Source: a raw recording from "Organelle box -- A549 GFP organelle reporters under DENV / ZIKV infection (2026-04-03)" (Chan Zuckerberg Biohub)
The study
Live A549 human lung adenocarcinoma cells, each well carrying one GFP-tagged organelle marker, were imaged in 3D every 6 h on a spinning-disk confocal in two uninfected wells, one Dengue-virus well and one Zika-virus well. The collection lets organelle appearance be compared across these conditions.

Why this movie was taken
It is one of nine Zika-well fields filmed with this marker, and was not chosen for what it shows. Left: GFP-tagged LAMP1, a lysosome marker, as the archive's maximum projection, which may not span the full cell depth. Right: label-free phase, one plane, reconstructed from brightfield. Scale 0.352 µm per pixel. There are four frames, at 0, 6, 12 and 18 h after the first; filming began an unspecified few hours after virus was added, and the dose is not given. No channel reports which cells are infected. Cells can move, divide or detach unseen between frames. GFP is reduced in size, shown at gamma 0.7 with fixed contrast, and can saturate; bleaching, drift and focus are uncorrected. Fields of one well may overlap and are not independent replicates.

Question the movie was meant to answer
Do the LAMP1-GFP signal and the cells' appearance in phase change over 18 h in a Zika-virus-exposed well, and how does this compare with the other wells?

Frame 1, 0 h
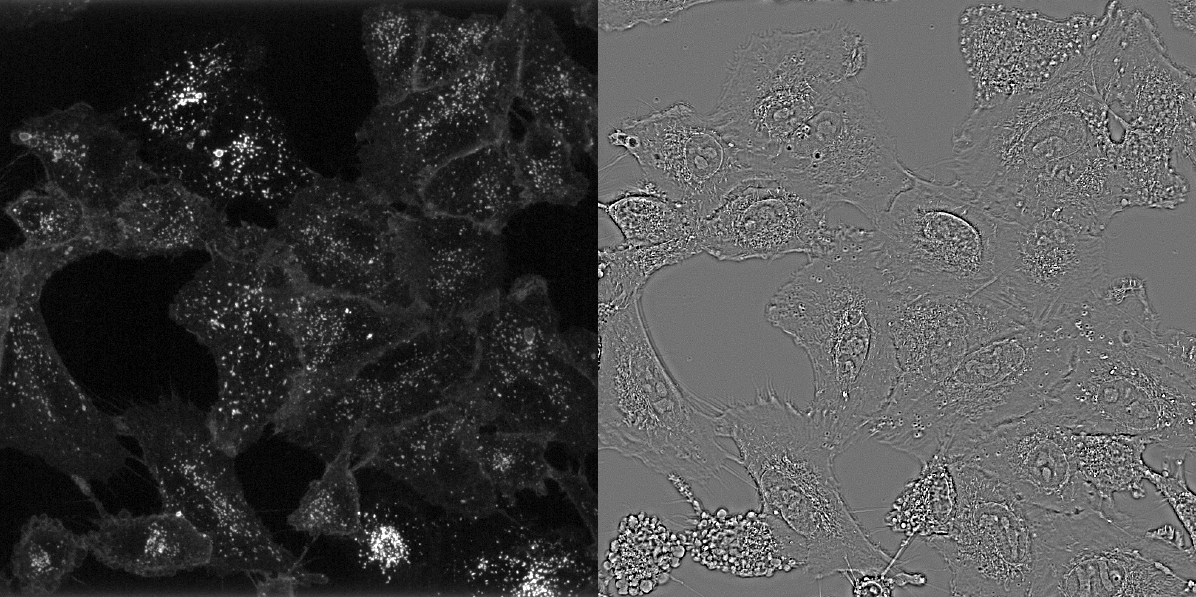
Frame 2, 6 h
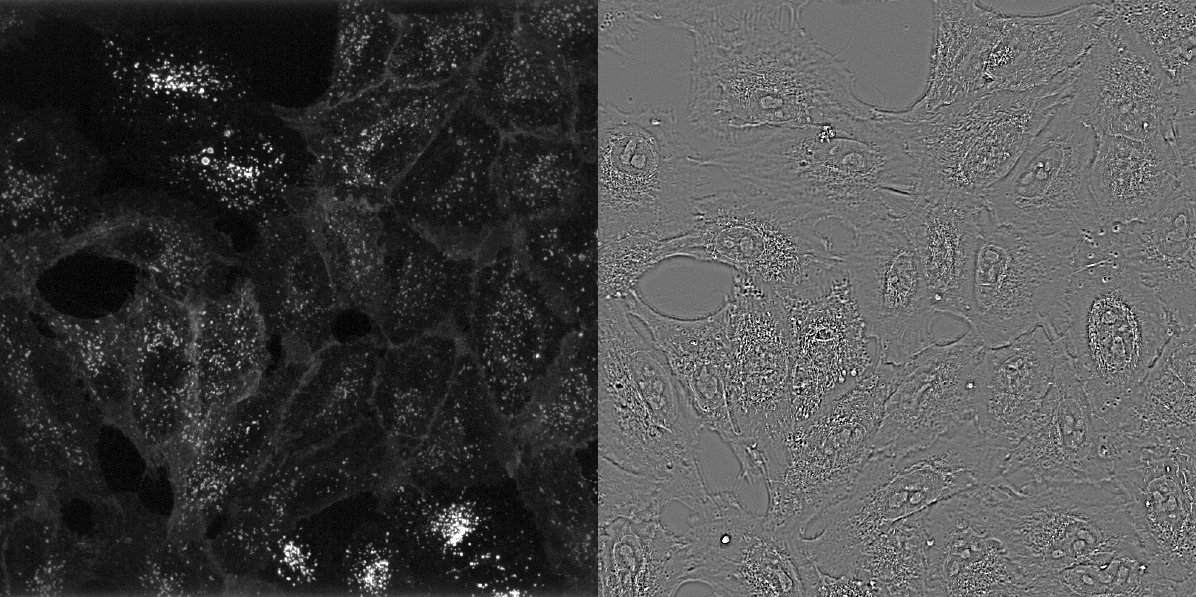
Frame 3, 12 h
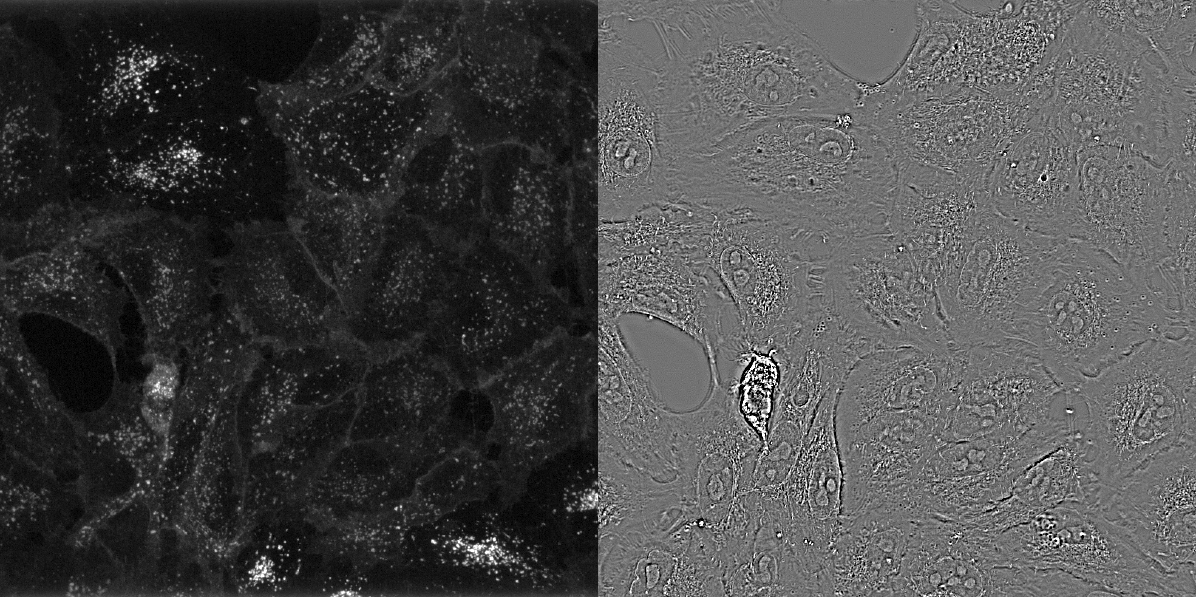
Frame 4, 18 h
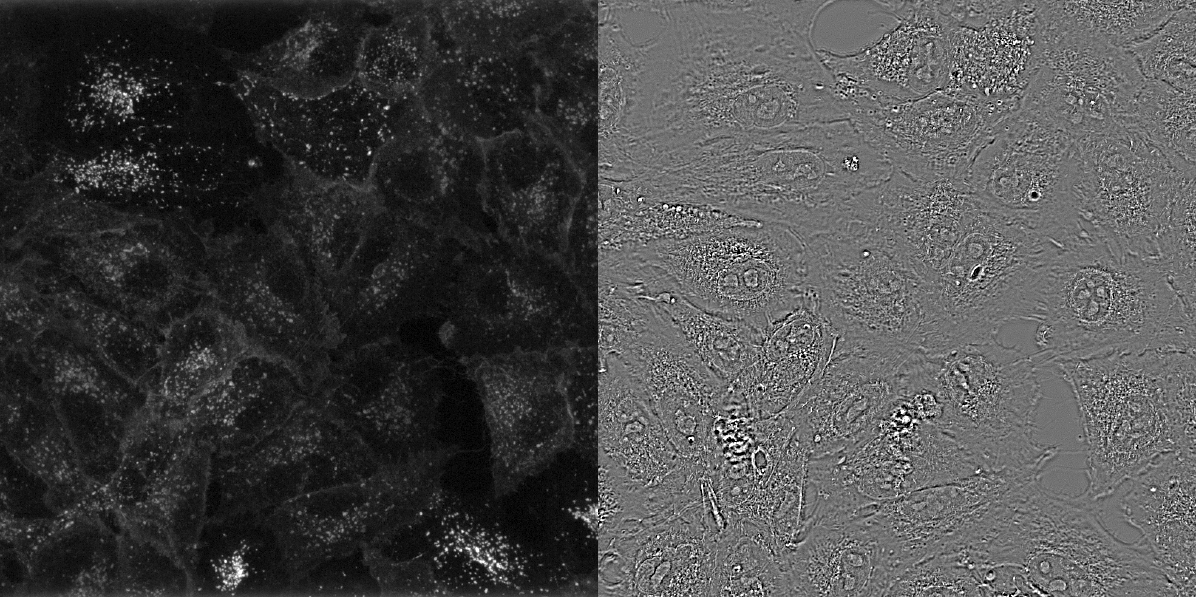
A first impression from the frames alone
Cells with intense lysosomes but almost no surface LAMP1 form a distinct, persistent state that occurs in neighbouring groups. In the frames, these cells combine very bright puncta with darker diffuse and border signal than their neighbours. The top pair keeps this pattern for 18 h while moving and changing shape, and the bottom group shows it too. A simple rise in tagged LAMP1 should raise both pools, as far as is known of LAMP1 passing through the plasma membrane. The inverse relation could mean faster retrieval from the surface, a direct Golgi-to-lysosome route, cleaved GFP retained in lysosomes, or autofluorescent untagged cells. The grouping suggests an inherited state (inference). Earlier notes found similar cells in uninfected and Dengue wells, so infection is not needed to explain it.

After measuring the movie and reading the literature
Some cells show LAMP1-GFP almost only in lysosomes
A few cells, in one uninfected and two virus-exposed wells, have unusually bright dots of the lysosome marker LAMP1-GFP but little of the haze and outline seen over their neighbours, and the one pair that could be followed (2 of 2 cells) kept this look for 18 hours.

Not tested, and needed for any cause: surface and total LAMP1, untagged cells, full-depth stacks and lineage. The claim of two discrete cell types was not established, and the claim of a general inverse relation came out negative.

LAMP1 sits in the lysosome membrane, but much of it passes over the cell surface on its way. Most cells here show both pools: dots, plus a haze with bright borders and filopodia, taken as surface LAMP1-GFP (inference). The first reader noticed cells with very bright dots and little haze. They are there.

In the top pair of the main movie, dots have about twice the median brightness of the rest at all four time points, and haze is about 0.3-0.4 of neighbours' above background. It is reduced, not absent, and 2 of 16 neighbour regions are as dark. Both cells of the pair keep the pattern for 18 h, although their brightest dots fade faster than the rest. The bottom group looks alike, but 2 of its 6 haze regions reach neighbour levels and its cells could not be followed at the edge.

Phase shows spread cytoplasm in the dark zones, brightness-matched dots are no broader than neighbours', and saturation is negligible. Gaps, blur and saturation therefore do not explain it. The maximum projection may not span the cell, so some loss of surface signal remains possible, though it would have to strike these cells and spare their neighbours.

Such cells recur in 2 of 5 other movies opened: an uninfected field and, as one edge cell, a Dengue field. One uninfected field has an intermediate; an uninfected and the other Zika field have no clear case. Infection is not required. Of 230 bright windows inside cells, only 52 have low haze, so bright dots usually go with ordinary haze.

My best guess is a mixed reporter line, some cells sorting the fusion better or building up cleaved GFP, at about 45%. The record gives no construct or clonality. A difference in trafficking is possible, since Arl8b loss shows that the balance can shift. Autofluorescent, weakly tagged cells stay open; ring-like bodies and dots brighter than tagged neighbours' argue against them only moderately. Senescence predicts more surface LAMP1, not less. Inheritance is untested.

No paper accompanies the data. The nearest work opened, PMC13193097, shows a lysosome-surface shift after knockdown; what is left as new is the difference between unperturbed cells of one line. An A549 LAMP1-NeonGreen paper does not describe it in the passages read. The practical point is that field-average LAMP1 brightness depends partly on how many such cells are in view.

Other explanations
1. A cell-state difference in LAMP1 trafficking, about 20%. For: Arl8b loss raises surface LAMP1 and impairs lysosomal delivery (PMC13193097), so the balance can shift. Against: nothing here measures endogenous or surface LAMP1.
2. Autofluorescent lysosomes in cells with little or no reporter, about 20%. For: haze near background, spread cells, a weak reporter by the experiment's name, no untagged control. Against: median puncta about twice those of tagged neighbours; a few ring-like bodies, by eye and not decisive. Both groups dim, which does not separate the two.
3. One continuous range with these cells at its tail, about 8%. For: no overall inverse relation, an intermediate cell, 2 of 16 neighbour regions as dark as the pair. Against: the low-haze column in the main movie. It could also coexist with 1.
4. Projection, depth, thickness or focus, about 5%. The archive's maximum projection may not span the cell, and full stacks were not available, so this is not fully excluded. Against: in-focus puncta beside dark spread cytoplasm, recurrence in other fields, persistence in the pair.
5. Senescence with more LAMP1 as whole cause, about 2%: PMC12419843 reports MORE surface LAMP1 in senescent cells.
6. Infection: not needed, since the cells occur in an uninfected well.
7. Inheritance: cannot tell. Adjacency was seen in few groups; no division giving rise to a pair was seen.

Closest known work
Nearest opened: PMC13193097 (passages). LAMP1 mainly reaches lysosomes by way of the plasma membrane; Arl8b loss returns it to the surface, and the effect differs between cell lines. Same: lysosomal delivery and surface LAMP1 can move in opposite directions. Differs: knockdown and cell averages. Left as new: unperturbed cells within one A549 reporter line that differ this way, with one pair stable over 18 h.

PMC12419843 (passages): high surface LAMP1 marks senescent cells; about 1% of non-senescent IMR-90 have it. Opposite combination, endogenous protein.

PMC8198894 (passages): stable A549 LAMP1-NeonGreen line. The passages returned describe no such subpopulation; figures and full text were not seen.

PMC5297682 (passages): review of direct and indirect routes and sorting motifs; its cited 1996 tail-spacing paper was not opened.

PMC11809577 (passages): a small LAMP1 pool at the plasma membrane and in LAMP carriers; no subpopulation in the passages.

Abstract only: PMC9577959, lysosomal mass in senescence; PMC8836802, unequal lysosome inheritance in neural stem cells.

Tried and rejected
- Whole-field tile plot: mixed background with cells; replaced by phase-gated windows.
- Overall inverse relation: came out against the claim; narrowed to a minority. The bright-punctum, low-haze filter of a check did recover the cells seen by eye.
- Mixture models: BIC 5092 for 3 components, 5101 for 4, 5111 for 2, 5291 for 1. Not used as proof of cell types, because windows are not independent and skew adds components.
- Decay as an autofluorescence test: both groups dim; bleaching, focus and detection threshold are mixed.
- Per-cell segmentation, clustering and inheritance tests: not done; too few groups, 6 h steps.
- Checks failed on a missing module.

